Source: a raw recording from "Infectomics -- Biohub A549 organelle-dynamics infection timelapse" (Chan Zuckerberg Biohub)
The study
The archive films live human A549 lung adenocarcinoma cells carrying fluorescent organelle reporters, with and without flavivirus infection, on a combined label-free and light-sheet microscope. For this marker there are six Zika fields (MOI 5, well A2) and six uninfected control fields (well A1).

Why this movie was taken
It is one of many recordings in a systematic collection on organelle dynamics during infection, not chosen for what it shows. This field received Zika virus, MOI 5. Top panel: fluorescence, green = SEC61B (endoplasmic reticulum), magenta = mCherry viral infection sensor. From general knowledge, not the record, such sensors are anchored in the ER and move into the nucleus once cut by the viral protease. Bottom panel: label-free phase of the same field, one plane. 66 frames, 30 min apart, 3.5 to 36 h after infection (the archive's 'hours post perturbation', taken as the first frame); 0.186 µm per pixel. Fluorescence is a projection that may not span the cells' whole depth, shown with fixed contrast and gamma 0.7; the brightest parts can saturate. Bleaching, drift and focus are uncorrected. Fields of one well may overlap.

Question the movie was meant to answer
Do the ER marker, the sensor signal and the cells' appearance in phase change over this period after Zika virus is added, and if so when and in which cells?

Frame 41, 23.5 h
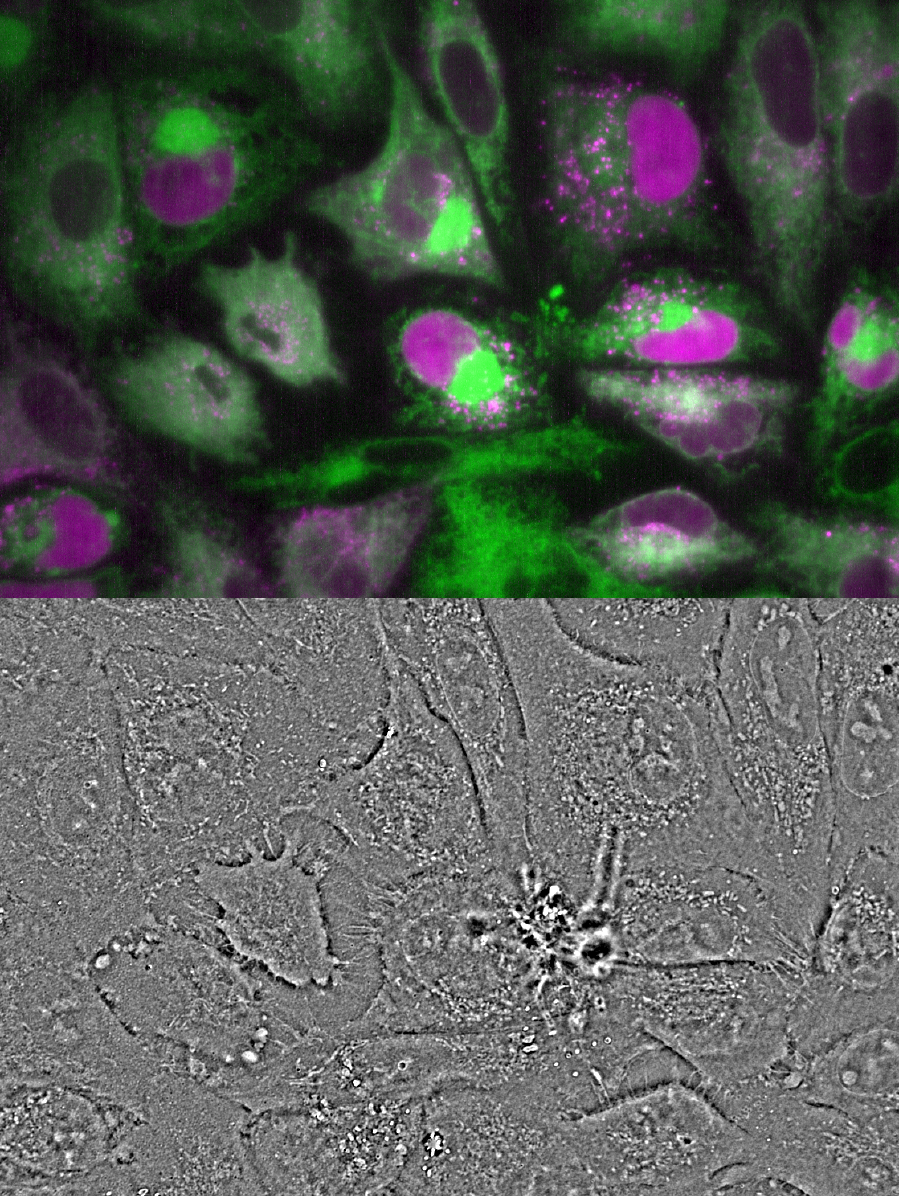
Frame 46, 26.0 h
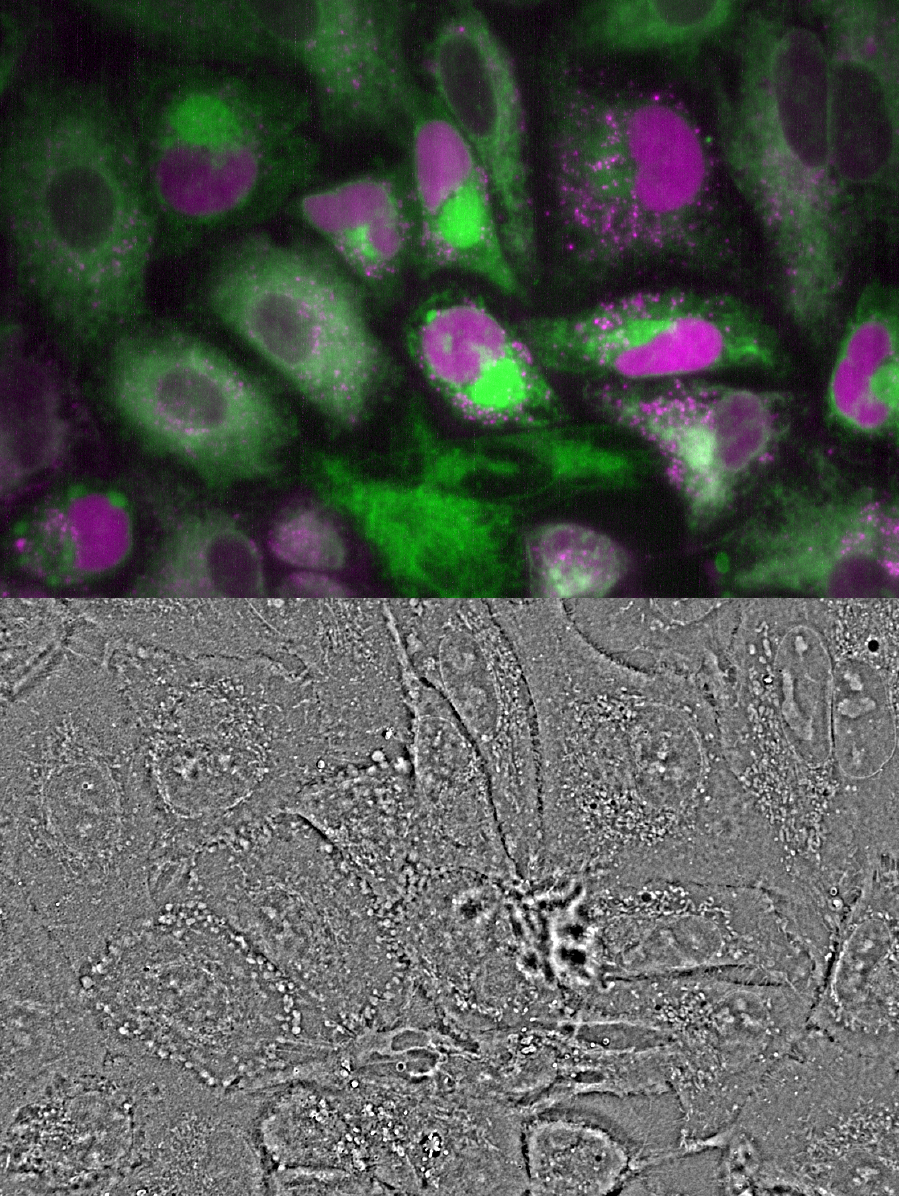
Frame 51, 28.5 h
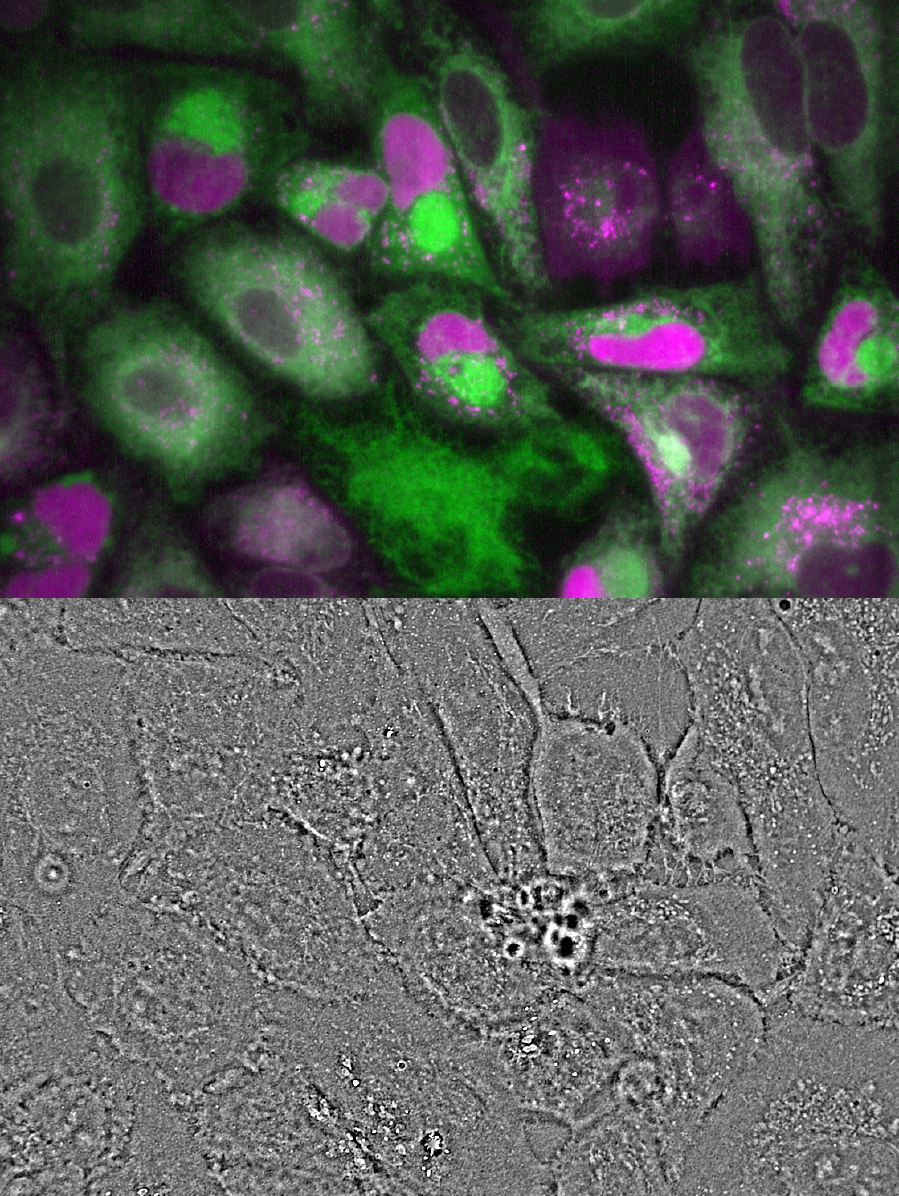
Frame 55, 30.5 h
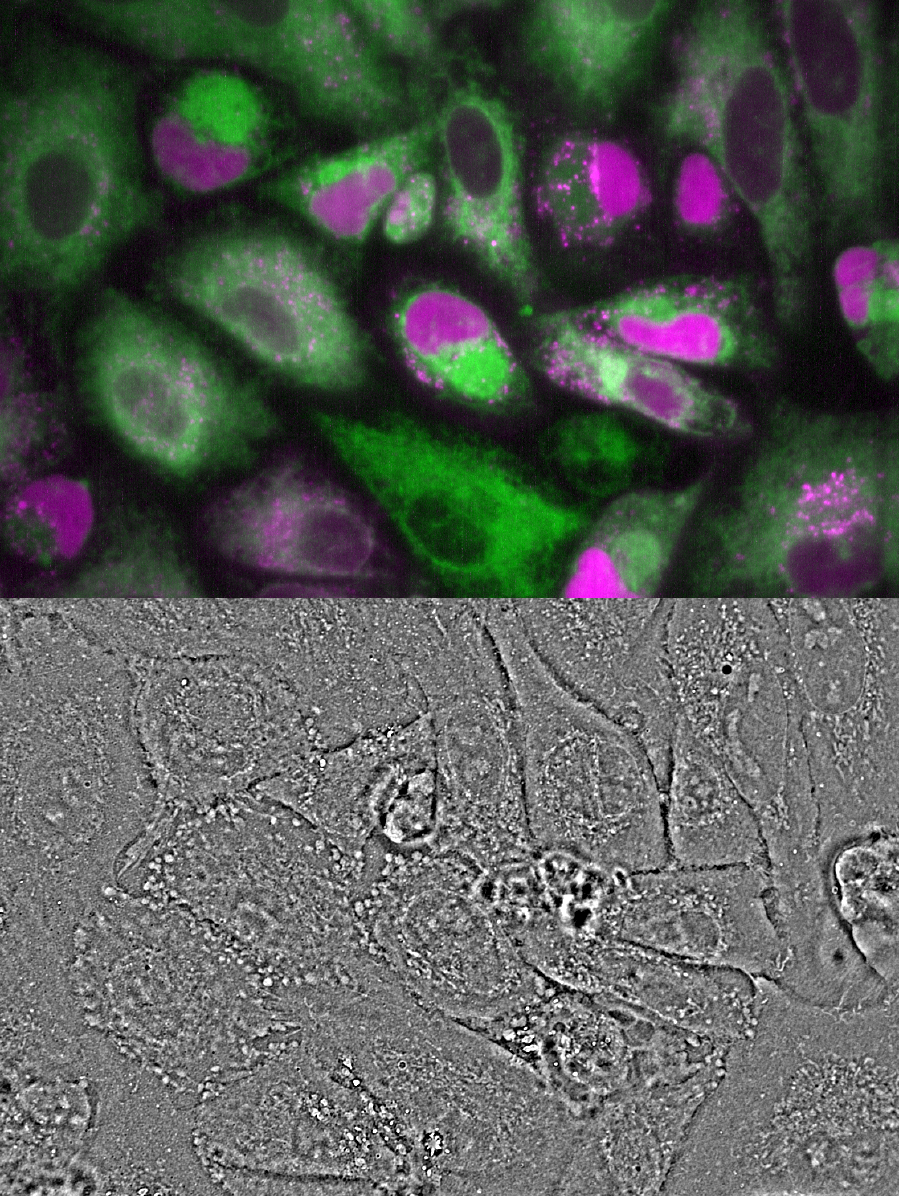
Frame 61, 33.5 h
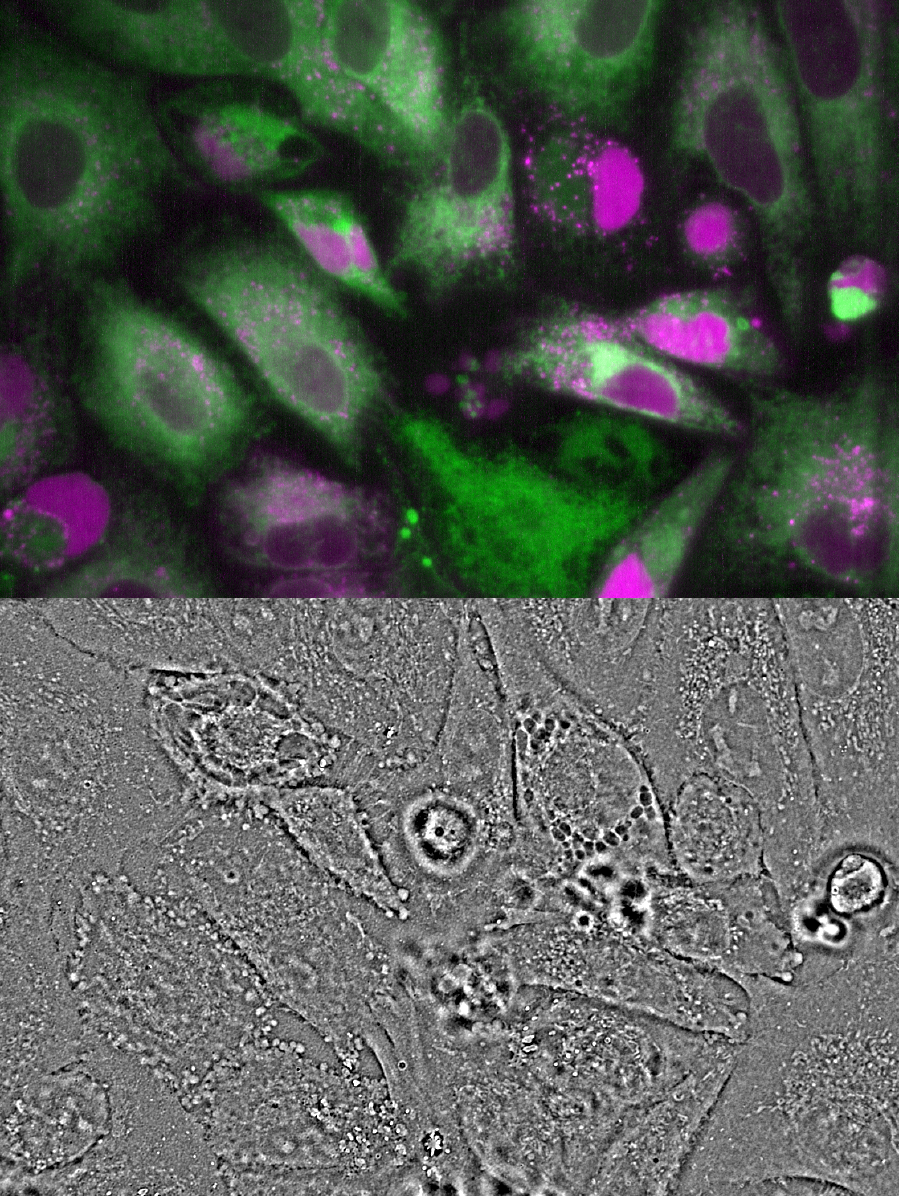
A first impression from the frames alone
A compact viral-type ER body passes through mitosis almost whole, mostly into one daughter, and that daughter dies first. Seen: SEC61B stays packed in one mass while the sensor disperses at 23.5 h. By 24.5-26 h the right daughter holds nearly all of it, and it rounds into a smooth body. That daughter fragments at about 29 h, while the sister with a small remnant stays spread with a sensor-filled nucleus. Known: ER is normally shared roughly evenly at mitosis. Inference: a cohesive replication compartment may resist mitotic ER dispersal, giving sisters unequal viral loads and possibly unequal fates. Against a simple rule: the puncta-rich cell's daughter that received the ER patch survives to 36 h, so one pair cannot show causation.

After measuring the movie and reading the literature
Virus-induced ER clump passes largely to one daughter
In two filmed divisions of Zika-infected cells carrying a bright compact clump of endoplasmic reticulum, most of the clump went to one daughter and a small piece to the other, but the daughter that got it died first in only one of them.

Not tested, and needed: viral RNA or protein label, centrosome label, full-depth volumes, and more divisions. So what follows describes an ER body and where it goes, not viral load or cause.

Seen. A Zika-exposed A549 cell with sensor in its nucleus enters mitosis with a compact ER body of about 70 µm². As the nuclear envelope breaks down the sensor disperses, but the body is still one mass at 24.0 h. From 24.5 to 28.5 h one daughter holds 81-90% of the dense ER signal by a fixed cut-off. By a second definition this is 63-92%, and its share of all ER signal is 59-74%. The body's apparent area halves at 24.5 h, then recovers. That daughter blebs at 29 h and is in pieces at 29.5 h; its sister remains at 36 h, narrower and with a growing ER patch.

Across five Zika fields of one well I noticed two divisions with a bright compact body, and both were one-sided. The second, in field_A_2_000001, shows one mass in metaphase; the sister received a small piece that faded (337 against 2390 px). A dim-cluster giant cell is a weak third. The single control field offered no body-bearing division, so it cannot show absence of the effect; its one measured division split 52:48.

Against this reading: a sensor-negative cell split its ER 59:41 and a ring-ER infected cell about 62:38, so moderate imbalance of total ER is ordinary. The relative threshold used for the second division also gave extreme values for pairs without a body, so I do not lean on its fraction.

The fate claim fails as a rule: the heir died first in 1 of 2 divisions (1 of 3). Both daughters in field_A_2_000001 live at least 13 h more, and an undivided body-bearing cell also dies.

Could processing produce it? A projection can hide part of a body above or below the imaged depth, and may explain the dip at 24.5 h and bias the shares. It is unlikely to create a body seen over many sharp frames. Saturation is at most 1.2% of the crop; the blurred frame was not used. Display scaling was inverted before measuring.

Nearest paper opened: aggresomes go to one daughter, which often fares worse (PMC1750924). Zika ER clusters are known to merge, seldom split and lie at the MTOC (PMC10754076, PMC13288479). What is left as new is two filmed divisions of such an ER body; I found no report of it in open PubMed Central searches.

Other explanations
Aggresome-like carriage at one spindle pole (about 35%, compatible with 1). For: ZIKV vesicles gather at the MTOC with aggresome features in A549 (PMC13288479); aggresomes go to one daughter (PMC1750924). Against: untested here, no centrosome marker.

Inherited body kills its heir (about 10-15%). For: 1 division, death about 4.5 h after two daughters are seen. Against: 0 of 2 further divisions; an undivided body-bearing cell, the central one, also dies at frames 60-61.

Ordinary uneven division (about 20% as full explanation). For: a sensor-negative pair splits total ER 59:41, and a ring-ER infected pair 61-63:37-39 without a compact body, close to 59-74% in pair 1 and 67-68% in pair 2. Against: a discrete body is seen in one piece at rounding and lies in one daughter.

Reporter-driven ER aggregate (about 10%). For: the reporter is overexpressed in some cells and a few detections occur in the control. Against: no persistent compact body seen by eye there.

Projection, focus or saturation artefact for existence of the body: about 3%; for the exact share inherited: about 20%.

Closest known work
Nearest opened: PMC1750924 (passages). Aggresomes pass through mitosis near one spindle pole into one daughter, which often later deteriorates and detaches while the free sister stays normal. Same geometry and proposed fate; the cargo differs (polyglutamine protein, not virus-remodelled ER). What is left as new: the same behaviour filmed for a Zika-associated ER body, in 2 divisions.
PMC13288479 (passages): ZIKV/WNV vesicles and modified ER cluster at the MTOC with aggresome features in A549; retrieved passages only speculate about daughter cells.
PMC10754076 (passages): live ZIKV ER compartments merge and seldom split; word search found no mitosis or daughter inheritance.
PMC13517270 (word search only): ZIKV NS3-built compartment; no match for mitosis, daughter or dividing.
PMC9640912 (passages): live ER plus protease reporter in dengue; no divisions found by word search.
PMC13337110 (abstract only): normal symmetric ER inheritance.
PMC8699624, PMC5303270, PMC5180086 (search results): ZIKV with MTOCs, spindle defects and mitotic abnormalities; not opened, so prior reports there are not excluded.

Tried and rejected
Death order set by body inheritance: rejected as a rule, 1 of 2 (1 of 3).
Relative threshold (twice the pair median): it gave 0.89-0.98 for field_A_2_000001, but also 0.98-1.00 for the ring-ER pair, 1.00 with an 1848 px region for a sensor-negative pair, and 0.74 for the control pair. It therefore cannot show that the 0.89-0.98 is special; that repeat rests on the visible compact body and its 337 against 2390 px regions, not on the fraction.
Ring-ER infected cell (field_A_2_000001, frames 37-40): no compact body, total ER 61-63:37-39, both daughters live; neither support nor refutation.
Giant cell (main, frames 48-53): 83-84% of total ER with one daughter, but its outline is over twice as large; weak support.
Automatic body counts are crude. Survey limits: infected fields seen at every frame only from 19 on and at reduced size, coarser before; control every second frame. Divisions could be missed.

